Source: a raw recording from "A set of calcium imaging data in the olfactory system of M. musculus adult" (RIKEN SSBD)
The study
Two-photon GCaMP imaging (Olympus FV1000) in living adult mice, at several levels of the olfactory system: sensory neuron cell bodies, their axon terminals in glomeruli, and mitral/tufted (M/T) cells. The collection compares activity during nasal airflow and during odors at several dilutions.

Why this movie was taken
It is trial 4 at airflow rate 300 (probably mL/min) in field anterior2 of the olfactory bulb, one of repeated trials; others in this field used rates 100 and 200. M/T cell dendrites in glomeruli carry GCaMP (variant not recorded), brighter when calcium rises. Both panels show the same 509 x 509 µm field (1.99 µm per pixel). Left: fluorescence, gray, lightly smoothed. Right: dF/F against the mean of 0-9 s, blurred 4 µm: black no change, red +30%, yellow +80%, white +150% or more, blue -25%, cyan -50%. 104 frames, 0.429 s apart, 0.0 to 44.2 s, 3-frame running mean. Airflow times were not recorded; onset near 13 s is only an estimate from sampled trials, offset unknown. No motion or bleaching correction, so tissue shifts can mimic signal at bright edges. Single sniffs are not resolved; flicker or banding may be aliasing.

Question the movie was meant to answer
Does calcium signal in M/T dendrites change during nasal airflow at this rate, and if so where, when and in which direction?

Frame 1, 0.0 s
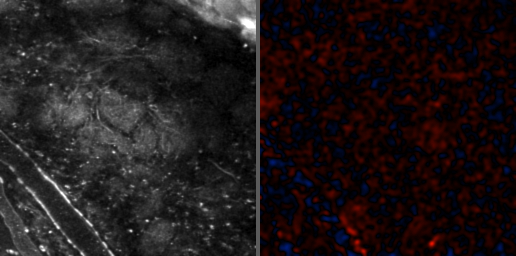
Mitral and tufted (M/T) cells each send an apical dendrite into a glomerulus, where its tuft receives glutamate from sensory axons that share one odorant receptor. Here the tufts form rounded patches of GCaMP-bearing neuropil, a cluster of them near the middle of the field, each somewhat under 100 µm across, with thin processes, probably M/T dendrites, running between and around them. Large vessels with dark lumens and bright walls cross one corner. The scattered bright puncta can't be identified here and may be autofluorescent.

In other work, many olfactory sensory neurons respond to mechanical pressure as well as odor, so airflow alone can drive glomeruli. Periglomerular and short-axon cells can in turn inhibit M/T tufts, so calcium could rise in some glomeruli and fall in others. The experiment tests which of these happens at this flow rate.

For now the tufts are at rest, before the estimated airflow onset. Calcium sits close to its baseline mean, with weak, grainy fluctuations and no glomerulus clearly standing out. A faint rise over the glomeruli on one side of the central cluster may be spontaneous or breathing-related activity, but it barely exceeds the noise. The stronger spots beside the vessel are probably tissue movement at a bright edge.

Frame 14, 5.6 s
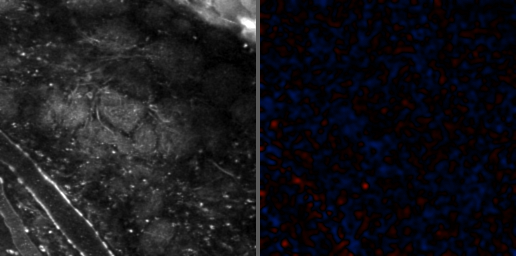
The M/T tufts stay at rest: no glomerulus holds a calcium rise or fall over these 5.6 s. One small glomerulus in the central cluster looks very slightly raised near 4.7 s but is back at baseline by 5.6 s, when weak dips lie over neighbouring tufts and the tissue between them. Changes this small and brief can't be told from noise, though weak breathing-driven input could hide among them. These frames also belong to the baseline average, so they should sit near zero unless activity fluctuates.

The faint rise at 0.0 s now looks less like glomerular activity: it extended across much of the field, including tissue between glomeruli, and had mostly faded by 0.9 s. A brief start-of-recording effect, such as early bleaching or settling tissue, is more likely. Scattered spots along the vessel walls and at single puncta still fit slight movement. This quiet, steady state gives a usable reference for any airflow response.

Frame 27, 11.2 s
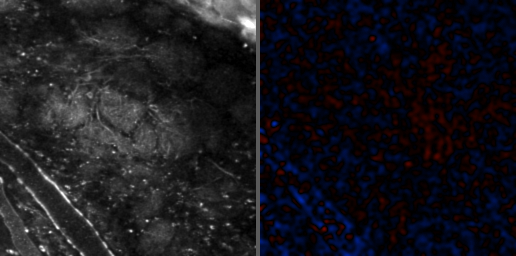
The M/T tufts show brief, weak calcium fluctuations but no sustained response. From about 6.4 to 7.3 s the core of the isolated glomerulus, far from the central cluster, drifts up by only +2–3%, and it is back to baseline by 8.2 s. At 8.6 s a diffuse rise of a few percent spreads over the central cluster and tissue beyond it. By 9.4 s it is clearest in parts of the cluster, including its far end, at about +3–4%, and it has largely faded by 10.3 s. At 11.2 s only a faint, patchy rise of that size remains on the far side.

The changes partly follow glomerular territories, so they may be spontaneous or breathing-driven sensory input shared by the dendrites within each tuft. They are hardly larger than the resting fluctuation of each glomerulus, though, and precede the estimated onset, so they are no evidence for airflow.

The vessel walls brighten at 6.4 s and dim along their length by 10.3–11.2 s, which fits small tissue or focus shifts. Such shifts could also contribute to the diffuse rise.

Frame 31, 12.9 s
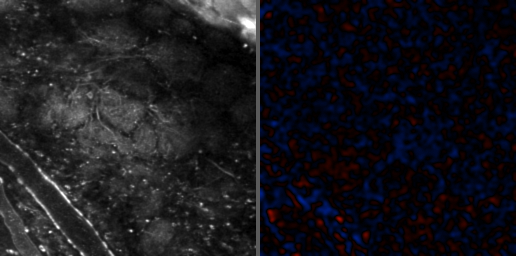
The M/T tufts still show only brief, weak activity, with no airflow response established by 12.9 s, about the estimated onset. Calcium at the far end of the central cluster stays about +2% until 12.0 s and is about 2% below baseline by 12.4–12.9 s. That dip is too small to call inhibition, as is a dip of about 4% in a small round tuft of the cluster.

The isolated glomerulus rises weakly, to about +5% at 12.0–12.4 s, and has largely lost its distinct signal by 12.9 s. It fills roughly the tuft's outline, so a short burst of shared sensory input, perhaps breathing-driven, is possible, and the running mean could stretch a one-frame event to this length. It is still less than twice the resting fluctuation of this glomerulus, so its opposite course to the cluster's far end is too weak to show that the two receive separate input.

The vessel walls show rises and dips running side by side, which indicates slight tissue displacement. The faint rise between cluster and vessel at 12.9 s matches no clear glomerulus.

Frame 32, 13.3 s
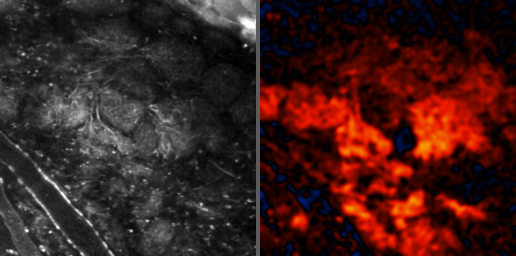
Many M/T tufts now raise calcium together, the first clear response and close to the estimated airflow onset. From near baseline at 12.9 s, the far end of the central cluster and the tufts on its other side reach roughly +25 to +40% on average by 13.3 s. The isolated glomerulus and smaller patches toward it join in at about +30%. The running mean probably dilutes this first step, so the real rise may be larger and sharper.

Dendritic stems entering the tufts and fine branches within them brighten too, placing calcium in M/T dendrites. Probably, airflow excites many sensory axons, whose glutamate depolarizes the tufts and opens calcium channels; spikes spreading back along the dendrites could add to it. Repeat trials of this field begin rising within the same 0.4 s, so a response locked to the stimulus is much likelier than a chance strong sniff.

The response is uneven: one large bright tuft lags at about +7%, and its small round neighbour sits about 4% below baseline. That dip was already there at 12.9 s, so it is no sign of inhibition evoked by the flow. Tissue shift can't explain such glomerulus-shaped rises, with the vessel walls little changed.

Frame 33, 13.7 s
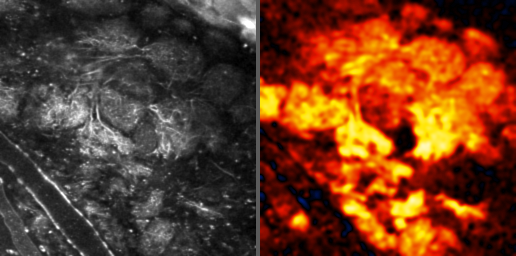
The M/T response strengthens and spreads to most glomeruli in the field. The tufts that led at 13.3 s roughly double, to about +70–90%, and a second group on the side away from the large vessel climbs from about +10% to around +50%. The second group is probably not driven much later. The half-rise time shifts steadily across the field by about 0.4 s, one frame period, as expected if one abrupt onset is sampled line by line during each scan. Any true lag left after that is about 0.2 s or less, too small to argue for weaker input or recruitment through local circuits.

Calcium also climbs in the dendritic stems and the bundle crossing above them, so the signal reaches beyond the tufts, as spread of dendritic spikes would predict.

The large bright tuft now rises weakly, by about +25%, well behind the bright glomerulus beside it. Scan timing can't explain that lag, because the two lie at the same level of the scan, so its drive is probably weaker or slower, though neighbouring out-of-focus neuropil may contribute to its signal. Its small round neighbour returns to baseline but still does not join. It may lack effective input or have excitation balanced by inhibition.

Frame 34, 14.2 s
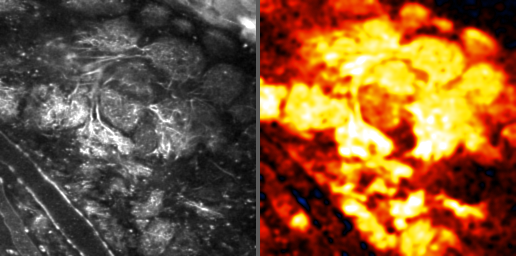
The M/T response is still building in most glomeruli. The leading tufts climb from about +70–90% to +105–130%, while the second group nearly doubles to about +85–100%. For the leaders, three roughly equal steps since 12.9 s fit one abrupt calcium rise spread out by the running mean. The second group follows the same course about one frame behind, most of which can come from the line-by-line scan, so a separate delayed drive is not shown. The isolated glomerulus adds about as much as before, but the small patches near it add less, so their rise may already be levelling off.

The crossing dendritic bundle reaches about +140%, rivalling the tufts, and the stems rise with it. This strengthens the case that activity spreads along M/T dendrites, probably as spikes.

The large tuft lags at roughly +50%, and its small round neighbour reaches only about +15%. Strong surrounding signal may leak into both, so their own excitation could be weaker still. No glomerulus shows a clear fall.

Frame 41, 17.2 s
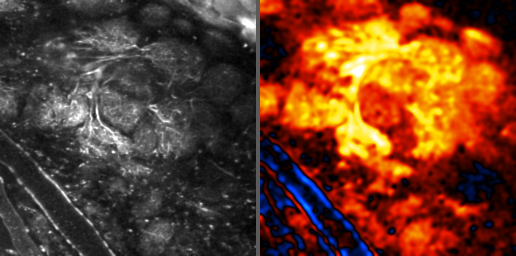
The M/T response peaks at about 14.6–15.0 s and then declines at different rates. The small patches near the isolated glomerulus fade first, to about +25% by 17.2 s. The far end of the central cluster and the second group fall alike, from about +125% to +65–70%, so the second group shows no sign of a separate, delayed drive. The vessel-side tuft keeps about +90%, the stems over +80% and the crossing bundle about +140%. Because decay varies, it isn't just GCaMP's off-rate: sensory adaptation, inhibition or falling input are candidates, and flow may still be on. The large tuft is the most transient of the cluster: it peaks near +70% at 14.6 s and drops to about +32% by 16.3 s, then holds. Its small round neighbour peaks near +43%, partly perhaps by leakage.

Beside the stems, a small triangular body with a dim centre, probably a neuron with GCaMP excluded from its nucleus, keeps climbing to about +95% at 16.7 s, after the tufts have peaked.

From about 16 s the large vessel's two walls move apart, and by 17.2 s it is about 9% wider. This is dilation, probably neurovascular coupling supplying active glomeruli. A dim area beyond the cluster's far end dips only 2–3%, too little to call inhibition.

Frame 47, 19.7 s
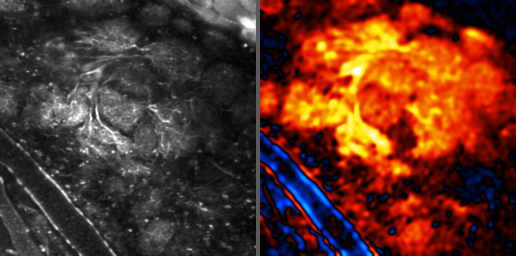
The M/T tufts settle into uneven, sustained activity rather than shutting off. The tuft nearest the large vessel and its stems still hold about +75–80% at 19.7 s, and the bundle crossing above them about +130%; the bright glomerulus beside that tuft changes little, near +70%. The second group pauses near +70% until about 18.5 s, then falls to roughly +40–50%, and the cluster's far end falls with it. Calcium held up this long after a 15 s peak probably needs continuing input, so flow may still be on, with adaptation or inhibition stronger in some glomeruli.

The small round tuft falls back to about +10% while the tuft on its vessel side stays high. Leaked light from that side must therefore be modest, so its earlier rise was probably partly its own, weak and short-lived. The large tuft holds about +35–40%.

The large vessel widens from about 9% to 14% above its resting 47 µm by 19 s, each wall moving outward by about 3 µm. Opposite movement on the two sides can't come from the small sideways shift of the tissue, so dilation is well supported. Extra blood absorbs light, so it could explain the weak dip beyond the cluster's far end, making inhibition there less certain.

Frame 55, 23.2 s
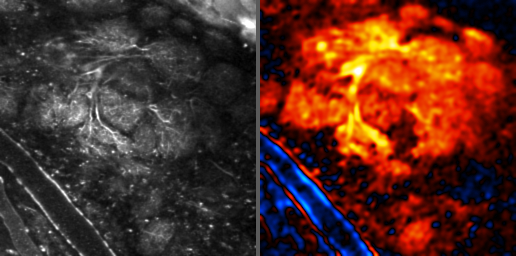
The M/T tufts keep up their uneven activity, with one small rebound before most weaken again. From about 21.0 to 21.9 s, calcium in the second group and the dimmer tuft bordering the large one climbs back by several percent, to roughly +60–65%, then falls to about +50% by 23.2 s; the tuft nearest the large vessel rebounds with them. The isolated glomerulus does the reverse, fading at 21.0–21.9 s and recovering afterwards. Separate sensory drive, perhaps grouped by breathing, could explain this, but a small focus shift is a real alternative.

The firmer change is decline: the tuft nearest the large vessel falls to about +55% and the bright glomerulus beside it to about +45%, while the stems stay near +70% and the crossing bundle near +125%. Adaptation or growing inhibition may be reducing tuft input while some M/T cells still fire. No general shutoff marks the end of flow. The small round tuft remains within about 10% of baseline.

The large vessel stays dilated but eases slightly, from about 14% to 12% wider than at rest, so the dilation is past its peak.

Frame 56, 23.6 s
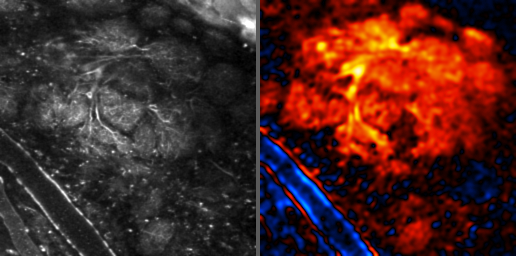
The M/T tufts weaken together over this single step, unlike the uneven decline before. The tuft nearest the large vessel falls from about +55% to +35%, and the bright glomerulus beside it from about +45% to under +30%. The stems slip from about +70% to +55%, the crossing bundle from about +125% to +100%, the second group to about +40%, and the isolated glomerulus to about +25%. Because stems drop along with tufts, M/T cells are probably firing less, not just losing local tuft input. A shared loss of sensory drive, such as flow ending or a pause between breaths, would produce this, and the running mean would spread out an abrupt drop. One step can't separate these from ordinary fluctuation.

Tissue between glomeruli also dims a little, so a small focus or brightness change may contribute. It can't easily explain everything, since the large tuft holds near +35% while its neighbours fall and the small triangular cell beside the stems edges up. The small round tuft stays near baseline, and the large vessel's dilation is unchanged.

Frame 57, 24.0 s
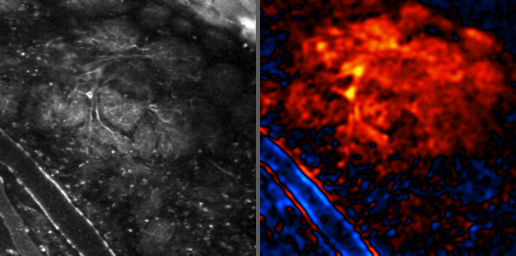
The M/T tufts keep losing calcium, so the drop at 23.6 s was not a one-frame fluctuation. The tuft nearest the large vessel falls again, to roughly +18%, its stems to about +40%, the second group slips to about +25–30%, and the isolated glomerulus loses its distinct signal. Two similar steps across tufts and stems fit an abrupt loss of drive spread by the running mean, making the end of airflow more likely, though a pause between breaths remains possible.

One small triangular cell beside the converging stems does the opposite: its calcium climbs to about +90%, from under +70% at 23.2 s, and a thin process becomes visible leading toward the neighbouring glomerulus. Its dim centre was visible while the tufts were active, so a juxtaglomerular cell body is likelier than a dendritic branch point. Rising as the drive falls suggests rebound or release from inhibition, though a focus shift could also sharpen it. Tissue between the cluster and the isolated glomerulus dips about 5% below baseline, so focus or blood absorption probably adds to the fall. The large tuft weakens only slightly, to about +27%, and the vessel stays dilated.

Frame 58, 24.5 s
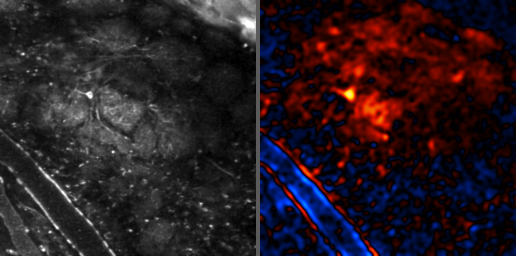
The M/T population is shutting off: most tufts lose calcium for a third step in a row. The tuft nearest the large vessel falls from about +18% to +7%, and the second group to about +8–10%. The stems and crossing bundle, still around +40–70% at 24.0 s, drop to about +20–30%. Three steps are what the running mean would make of one abrupt loss of drive, so airflow probably ended near 23.5–24 s, though GCaMP decay blurs the timing.

The large tuft does not follow. It holds near +30%, with its strongest branches around +45%, and now stands out in the shape of its own glomerulus, so a general focus or brightness change can't explain the shutdown. It may receive separate input or be released from inhibition by its neighbours.

The triangular cell climbs again, to about +110%, while the adjacent stems go quiet. It is therefore active on its own rather than glowing with the stems, which supports a juxtaglomerular neuron with a rebound at the end of the drive. The vessel has barely begun to narrow, so the dilation outlasts the activity.

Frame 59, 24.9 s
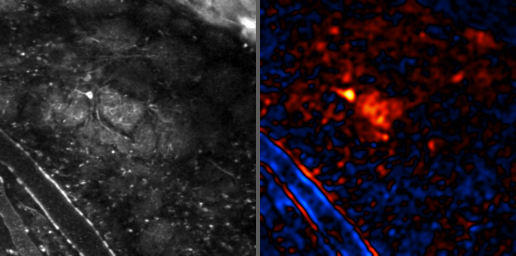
The shutdown is now nearly complete across the M/T population, leaving mainly one glomerulus and one cell active. The second group, the dendritic stems and the crossing bundle fall to within roughly 15% of baseline, with patchy weak dips between them. This fourth, smaller step runs past what the running mean alone would add to an abrupt stop, so it is probably the tail of calcium clearance and GCaMP unbinding.

The large tuft holds near +30% on average, with patches around +45%. With its neighbours dark, leaked light can't account for this, so the activity is its own. It is patchy within the glomerulus, so some dendrites may carry more of it. Lasting sensory input, release from inhibition, or the prolonged dendritic excitation known in M/T cells from other work could sustain it.

The triangular cell reaches its peak, about +120%, along with a short tapering process that runs into the edge of the neighbouring bright glomerulus. That favours a juxtaglomerular neuron, perhaps an external tufted cell of that glomerulus rather than of the large tuft. Responses to stimulus offset are known in a small minority of such cells (PMC3578271). The large vessel is starting to narrow, from about 11% wider than rest at 24.0 s to about 9%.

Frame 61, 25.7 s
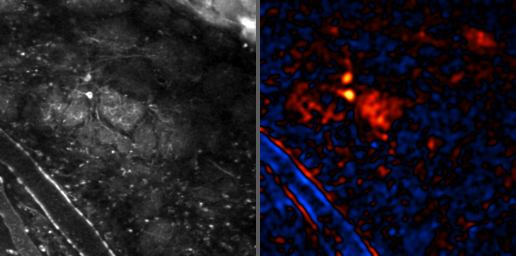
A second small cell is now switching on while the rest of the M/T population finishes shutting down. It sits just beyond the triangular cell, and its calcium climbs from about +30% at 24.9 s to roughly +70% at 25.7 s, when it also stands out as a rounded body with thin processes. The triangular cell stays above +110%, so these are probably two juxtaglomerular neurons active after the drive has ended. Release from inhibition could produce such an off-response. A focus shift could bring the second cell into view, but its immediate neighbour barely changes.

The triangular cell's process enters the neighbouring glomerulus, where a branched pattern regains about +20–25% as that cell peaks. These branches are therefore probably its tuft, though the fine connections within the glomerulus can't be followed.

The large tuft eases slightly, to about +23% on average. A small, dimmer glomerulus near the bright tissue edge also keeps about +14% after its strong main response, so the large tuft is not quite alone. The large vessel continues to narrow, to about 7% above rest. The second group's remaining signal has gone.

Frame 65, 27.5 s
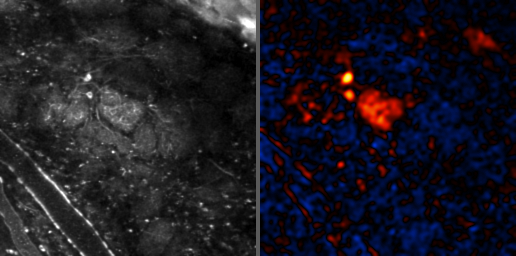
The large vessel has almost returned to its resting diameter. It was about 10% wider at 24.5 s, as the M/T tufts shut off, and narrows steadily to about 7% by 25.7 s and 2% by 27.5 s, its two walls moving inward together. Recovery thus starts within about a second of the shutdown and takes about three more, a lag that neurovascular coupling predicts.

The activity that outlasted the drive continues unevenly. The large tuft recovers a little, to about +30% on average with branches near +40%, and fills its glomerulus more evenly, so most of its dendrites probably share the sustained input or excitability. The second small cell climbs to about +115%, while the triangular cell declines from about +110% to +63%. Their opposite courses suggest separately driven neurons, although a small focus shift could contribute. The triangular cell again shows a dim centre, as expected if GCaMP is excluded from a nucleus, supporting a cell body. The branched pattern beside it fades with it, which strengthens the idea that the branches are its own.

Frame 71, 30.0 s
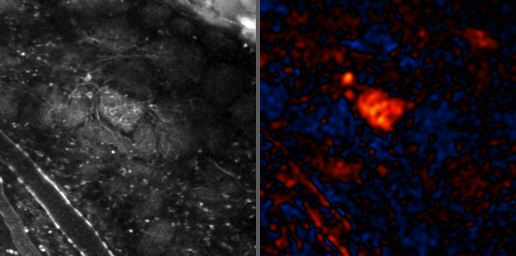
The large tuft now carries the only strong, glomerulus-wide activity left. It builds slowly from about +29% at 27.5 s to +35% at 28.7 s and holds there, roughly six seconds after most M/T tufts shut off. GCaMP's slow decay can't explain a plateau, let alone a rise, so continuing input or self-sustaining excitation within this glomerulus is likely. The small glomerulus near the tissue edge keeps a much weaker tail, near +11%.

The two small cells decline in sequence. The triangular cell sinks to about +24%, while the second holds near +115% until about 28.7 s, then falls to roughly +55%. The large tuft stays high throughout, so these cells probably don't drive it. The branched pattern beside them has gone.

The large vessel reaches its resting diameter at about 28.3 s and then narrows slightly past it, by about 2% at 30.0 s, both walls moving inward, consistent with a small post-dilation undershoot. Weak, diffuse rises, including one of about +8% between cluster and vessel, appear over the same period. Less blood absorption, tissue shift or faint late input could produce them.

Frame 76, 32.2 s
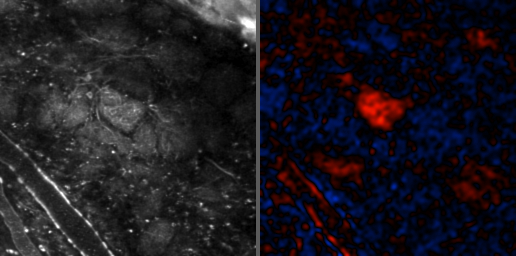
The large tuft is finally letting go of its prolonged activity: its calcium holds near +30–35% until about 31.3 s, then falls to roughly +20% by 32.2 s, across the whole glomerulus. Most tufts lost their signal within about 1.5 s when the drive ended, and this fall is not yet complete, so waning input or fading self-sustained excitation is likelier than GCaMP decay after an earlier stop. Neighbouring tufts stay near or slightly below baseline, so a general focus or brightness change is unlikely.

The second small cell fades faster, from about +55% to +16%, and the triangular cell is close to baseline. No new activity follows their silence, so the late after-response is probably winding down throughout this local group.

The weak patch between cluster and vessel persists near +9%, and another of about +5% becomes clearer on the far side of the field from 30.9 s. Both are faint and not clearly bounded by glomeruli, so late neural input remains unproven; the far-side one lies where a weak dip accompanied the dilation, so reduced blood absorption is plausible there. The large vessel stays about 2–3% narrower than at rest, or slightly out of its original focus.

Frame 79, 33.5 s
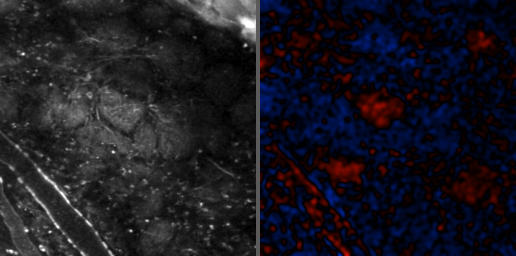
The large tuft's prolonged activity drops sharply and then levels off: calcium falls from about +21% to +12% by 32.6 s, then eases only slightly, to roughly +10%, by 33.5 s. With the fall that began after 31.3 s, this makes three unequal steps, from about +31% to +12%, before a low shelf. The running mean would turn one abrupt partial loss of drive into about three steps, so such a loss is possible, but the larger trend is a slow decline. The remaining signal is patchier, so some dendrites may still receive input or clear calcium more slowly.

The second small cell is down to about +10% and the triangular cell to about +6%, so neither shows strong activity any longer. Neighbouring tufts stay weakly below baseline, consistent with undershoot, bleaching or focus drift.

The patch between cluster and vessel stays near +9% and the far-side one near +3–5% while the tuft declines. Dim glomeruli with separate late input are possible, but unproven. The large vessel stays about 2–3% below its resting width, without further narrowing.

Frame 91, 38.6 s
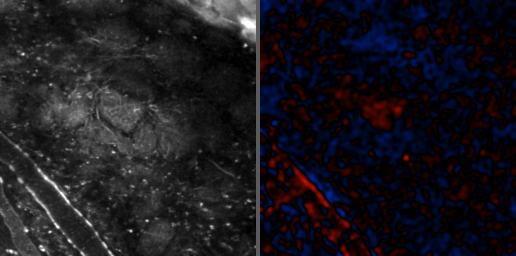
The large tuft keeps a weak, fluctuating calcium tail about 15 s after most M/T tufts shut off. It recovers slightly, to about +12–13% at 33.9–34.7 s, sinks to about +4% by 36.5 s, and returns to +7–8% by 37.8–38.6 s, each time within the outline of its glomerulus. The dips and recoveries don't suit a slowly settling baseline, so faint residual input or excitability within this glomerulus is likelier.

The second small cell brightens again at the same time as the tuft's first recovery, to about +20% at 34.3 s, and is near baseline by 36.5 s. The shared timing hints at common late input, but one small event can't show that the two are connected.

The three faint patches disappear on separate schedules. The far-side one fades to about +1% by 35.6 s, the one between cluster and vessel weakens from 34.3 s and goes by about 37.8 s, and the small glomerulus near the bright tissue edge, active since the main response, loses its last +6–8% between 36.5 and 37.8 s. Uniform focus drift would not time them separately.

The large vessel stays about 3% narrower than at rest, without further change. The few new bright points coincide with puncta and are probably not neural.

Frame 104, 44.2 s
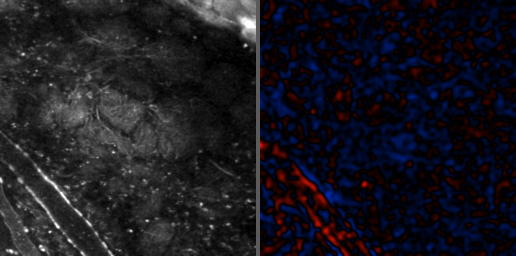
The large tuft finally falls silent, after one last small burst. Its calcium rises from about +7% to +13% at 39.5–39.9 s, filling the glomerulus, then drops to about +2% by 40.8 s, flickers back to about +7% at 42.0 s and is gone by 42.9 s. The late tail was therefore probably weak, fluctuating input or excitability within this glomerulus, lasting some 16–18 s after most tufts shut off. The second small cell rises to about +14% together with the burst at 39.5 s, as it did in the tuft's earlier recovery, so the two may share input. A branched rise beside the stems at 43.3 s is too brief to interpret.

The weak dips in neighbouring tufts become less distinct by 44.2 s, which favours a reversible undershoot or blood effect over bleaching. The large vessel remains about 3% narrower than at rest, both walls lying slightly inward; slight constriction fits, but a small change of focus is not excluded.

Overall, M/T tufts respond mainly with widespread, uneven excitation from about 13 to 24 s, probably during airflow. One glomerulus long outlasts it, and clear inhibition was never established.

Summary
M/T cells receive glutamate from sensory axons onto dendritic tufts in glomeruli, and GCaMP reports the resulting calcium. From 0 to 12.9 s the tufts stayed near baseline, with only weak, brief fluctuations. At 13.3 s many rose together. Most glomeruli had joined by 13.7 s, and the response peaked near 14.6–15.0 s at about +100–150% in the leading tufts and crossing dendrites. A second group appeared slightly later, but mostly as line-by-line scanning of one abrupt onset would produce. The large tuft rose late to a brief +70%, and the small round tuft joined weakly, to about +43%. Activity then declined unevenly but persisted, probably reflecting continued drive opposed by adaptation or inhibition.

Between 23.6 and 24.9 s most tufts and stems shut off. The large tuft stayed near +25–35% until about 31 s, then declined, with a last small burst at 39.5 s; a small glomerulus near the tissue edge kept a weaker tail until about 37 s. Two small, probably juxtaglomerular, cells rose as the drive ended and were nearly quiet by 33.5 s. The large vessel dilated from about 16 s, by up to 14%, and recovered between 24.5 and 28.3 s. By 44.2 s the tufts were near baseline.

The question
Yes: M/T dendritic calcium changes, and the direction is overwhelmingly upward. The frames at 13.3–15.0 s show the rise across most glomeruli, stems and the crossing bundle, and those at 23.6–24.9 s show the shutdown. Glomerulus-shaped signals, largely gone by 27.5 s apart from the large tuft, rule out tissue shift as the main cause. Inhibition was not established: the small round tuft's early dip preceded the response, and late weak dips could reflect undershoot, blood or focus.

Where, when and direction are clear. The flow times are unrecorded, but four other trials in this field (two at 300, one at 200, one at 100) begin rising within the same 0.4 s, and those at 300 and 200 shut off over the same 23.6–24.9 s. Such locking makes airflow far likelier than chance sniffing. In the single trial examined at 100, most tufts were near baseline by 18–20 s, which suggests that sustained drive depends on rate; more trials are needed to prove it.

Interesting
1. The large tuft responded briefly and moderately during the main response, yet stayed active after its neighbours shut off (27.5 s). Separate input, release from inhibition or self-sustained excitation could explain this. The persistence is clear and recurs in the other 300 trials; its cause is not. Image sensory terminals in the same glomerulus, and block GABA receptors locally.

2. Two small cells stood out as the drive ended. The triangular one was already active during it, then climbed from under +70% to about +120% by 24.9 s; the second switched on at 24.9–25.7 s and outlasted it. They are probably juxtaglomerular neurons with off-responses, which are known but uncommon among such cells (PMC3578271). The triangular cell sends a process into the neighbouring glomerulus, whose branches fade with it, so it may be an external tufted cell. Both rise at the same time in other 300 trials, which makes a chance focus shift unlikely, though cell type is unproven. Volumetric imaging, cell-type labelling and varied flow durations would test this.

3. The large vessel's walls moved apart about 3 s after activity rose, each by about 3 µm at 19 s, then came back within 4–5 s of the shutdown. Dilation by neurovascular coupling is likely, since a sideways shift can't move the two walls in opposite directions and another 300 trial shows the same course. The late narrowing of about 3% is uncertain and may be focus. Dye-filled vessels would show whether flow changes too.

